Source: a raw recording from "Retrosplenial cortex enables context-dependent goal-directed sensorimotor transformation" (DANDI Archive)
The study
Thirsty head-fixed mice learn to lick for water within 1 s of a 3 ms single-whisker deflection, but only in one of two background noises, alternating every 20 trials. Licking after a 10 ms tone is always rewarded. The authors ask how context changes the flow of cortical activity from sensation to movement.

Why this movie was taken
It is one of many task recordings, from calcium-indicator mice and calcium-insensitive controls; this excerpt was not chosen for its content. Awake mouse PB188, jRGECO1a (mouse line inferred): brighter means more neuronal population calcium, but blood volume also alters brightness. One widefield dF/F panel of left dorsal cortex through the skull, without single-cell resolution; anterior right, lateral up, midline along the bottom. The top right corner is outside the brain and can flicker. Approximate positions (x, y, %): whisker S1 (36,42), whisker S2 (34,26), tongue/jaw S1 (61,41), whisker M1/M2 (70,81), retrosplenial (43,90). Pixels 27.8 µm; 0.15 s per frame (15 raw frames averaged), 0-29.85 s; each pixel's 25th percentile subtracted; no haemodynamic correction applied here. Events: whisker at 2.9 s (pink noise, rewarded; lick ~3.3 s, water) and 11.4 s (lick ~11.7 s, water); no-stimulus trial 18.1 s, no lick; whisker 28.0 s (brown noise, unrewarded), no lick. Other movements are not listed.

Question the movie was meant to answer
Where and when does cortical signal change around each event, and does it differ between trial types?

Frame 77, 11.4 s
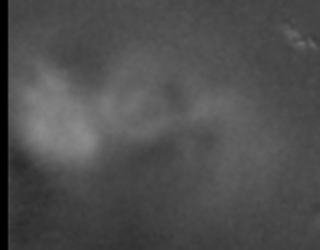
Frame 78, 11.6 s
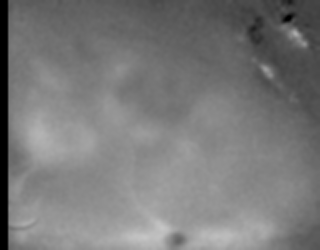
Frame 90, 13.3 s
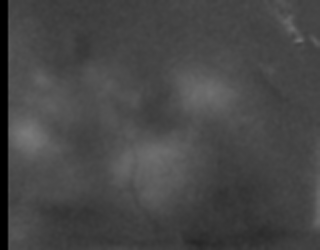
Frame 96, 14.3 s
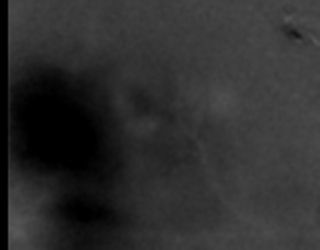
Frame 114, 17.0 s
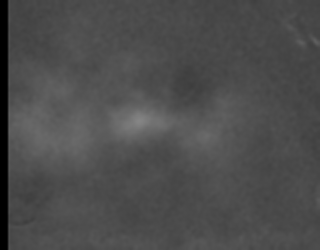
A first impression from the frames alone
Visual and retrosplenial cortex alternate between deep silence and recovery about every 0.3 s. Seen: visual cortex reaches the display floor at 14.3 s, is nearly recovered one 0.15 s step later, and is at the floor again at 15.3 s together with the retrosplenial lobe. The notes record further reversals near 14.6, 14.9 and 15.6 s. Limb, mouth and frontal cortex do not share dips of this depth. Established: blood volume rarely reverses this fast, and a 5 Hz visual-retrosplenial oscillation in awake mice is cited in the notes. Inference: synchronised pauses in firing, possibly such a rhythm sampled too slowly. A 0.3 s period is exactly two frames, so it may be an alias of a faster rhythm. The dips go well below baseline, which implies that these areas normally hold considerable tonic calcium.

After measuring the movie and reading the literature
Awake visual cortex flickers near 3 times a second
For about 1.5 s in one recording, calcium signal over an awake mouse's visual cortex fell and recovered about three times a second, partly together with neighbouring retrosplenial cortex, which is probably a bout of the already described 3-6 Hz resting rhythm but could be irregular dips that alternated by chance.

The pixels show what the first reader described, once. From 14.25 to 15.75 s, visual cortex alternated between deep and shallow signal almost every frame, then rebounded; the retrosplenial lobe joined at the start and again at 15.3-15.75 s. The flips are many times those over lateral brain, without image motion, and survive moving the visual ROI. 'Silence' is an inference: minima are clipped at the floor, and no spikes were recorded. The areas are partly coupled (fast r = 0.44-0.73), and one can rebound while the other stays down.

The main weakness is rhythm. The visual run of seven does not beat surrogates. Across four jRGECO1a movies I counted three visual runs of five or more, against about 4.1 expected by chance; retrosplenial runs number twelve against about six, half of them in this movie. A visual spectral excess is absent in five of five movies; a retrosplenial one is present in three of five. Whisker cortex sometimes shares it, so the pair is not exclusive. What repeats is fast, deep dips: visual in three of four other calcium movies, retrosplenial only in the fourth. They are absent from the one tdTomato control, which speaks against blood or light but, being smooth, does not test rhythm.

The sampling concern is answerable in part. Fifteen-frame averaging can give a neat two-frame appearance, but simulated 5-6 Hz bouts gave such a run in at most 2% of trials, against 23-72% for 3-3.67 Hz. In the same mouse at 0.1 s per frame, two control-site trials keep a retrosplenial peak at 3 Hz. The first reader's undersampled 5 Hz rhythm is therefore unlikely, though its family may be right.

The bout began about 2.5 s after a rewarded lick, but visual fast activity was clearly raised after only one of eight rewarded licks, so I drop any link with reward.

My reading, at about 60%, is the known 3-6 Hz rhythm of resting mouse cortex: visual bouts in immobility with 50-150 ms gaps in firing, widefield 3-6 Hz power in visual, somatosensory and retrosplenial cortex, and visual-retrosplenial voltage bouts at 5 Hz. Larger fast activity when limb signal is low fits in three of four movies and fails for visual cortex in the fourth; movement itself was not measured. Irregular dips alternating by chance remain at about 30%. The source passages I read do not mention such a rhythm, and its averages would cancel it. Little is new beyond one example. The deciding data are the unclipped 100 Hz frames with face video and LFP.

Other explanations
1. Irregular local down-like dips that alternate by chance at a two-frame step: about 30%. For: visual run and visual counts do not beat shuffled steps; the later visual depression at frames 187-197 is irregular. Against: retrosplenial alternation score, spectra, and the 0.1 s movie.
2. Post-ripple deactivation: about 5%, not exclusive. For: awake ripples hyperpolarise agranular retrosplenial cortex most and fastest (PMC9876570). Against: here visual cortex is at least as deep, and a train of dips. Untested.
3. Blood volume, motion or illumination: about 3%. Against: one-frame reversals, no alternating shift, flat lateral brain, smooth tdTomato control (one 30 s movie, another mouse, which also rarely alternates by chance, so it tests fast amplitude and not rhythm). Blood volume may set the slow negative level.
4. Undersampled 5 Hz rhythm, the first reader's suggestion: about 2%. It would show at 1.67 Hz and gave the run in at most 2% of simulations.
5. Epileptiform events known in some GCaMP lines (PMC5604087, abstract only): below 2%; no giant positive transients alternate here.

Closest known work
Nearest: PMC6367010 (Senzai et al. 2019, passages opened): 3-6 Hz LFP rhythm in V1 of waking immobile mice, in bouts of several seconds, with non-spiking periods of 50-150 ms like DOWN states, reduced by movement and arousal; its discussion cites milk reward raising such a rhythm in cats. Same: area, frequency, dips. Differs: electrodes, no retrosplenial map, stillness known.
PMC7758730 (Jacobs et al. 2020, opened): haemodynamically corrected widefield GCaMP in task mice; 3-6 Hz power in visual, somatosensory and retrosplenial cortex; muscimol over visual cortex cut it to 19%; higher with disengagement and small pupil. Same method and band. Differs: mean power; reward desynchronised cortex.
PMC12894671 (White et al. 2026, opened): voltage imaging, 5 Hz bouts in V1 co-occurring in retrosplenial but not barrel or motor cortex. Same pair of areas. Differs: 5 Hz, voltage, about 18 ms lag.
PMC9876570 (opened): awake-ripple retrosplenial deactivation.
PMC6181368 (opened): Thy1-jRGECO1a half-decay 110-180 ms, so one-frame falls are feasible if this line is alike.
PMC8018737: abstract only. Einstein et al. 2017 seen only as a citation.
Left as new: only a single-bout jRGECO1a example in a whisker task.

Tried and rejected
Reward-triggered bout: 1 of 8 rewarded licks for visual; retrosplenial clearly raised after 2 of 8. Regular visual bouts as a repeated finding: 3 vs about 4.1 by chance. Visual spectral peak: not significant in 5 of 5 jRGECO1a movies. Exclusivity: whisker S1 and mouth cortex flicker as strongly in 849, whisker S1 in 101, and mouth cortex nears the floor at frames 14-15 and 144 of the main movie. Tight synchrony: fast r = 0.44-0.73. Global flicker or every-second-frame splice: rejected. Motion: rejected. 5 Hz alias: rejected. 'Dips below baseline imply high tonic calcium': weak, since zero is the clip's 25th percentile (visual median +1.2).
Projection, averaging, excerpting: 15-frame averaging with 0.15 s sampling attenuates and folds fast rhythms, so it may give the neat two-frame look and hide the exact frequency, but averaging cannot create deep local dips. Clipping hides depth. The clip percentile sets only the zero. The excerpt was not chosen for content, but this bout was picked by eye, so its p values are optimistic.

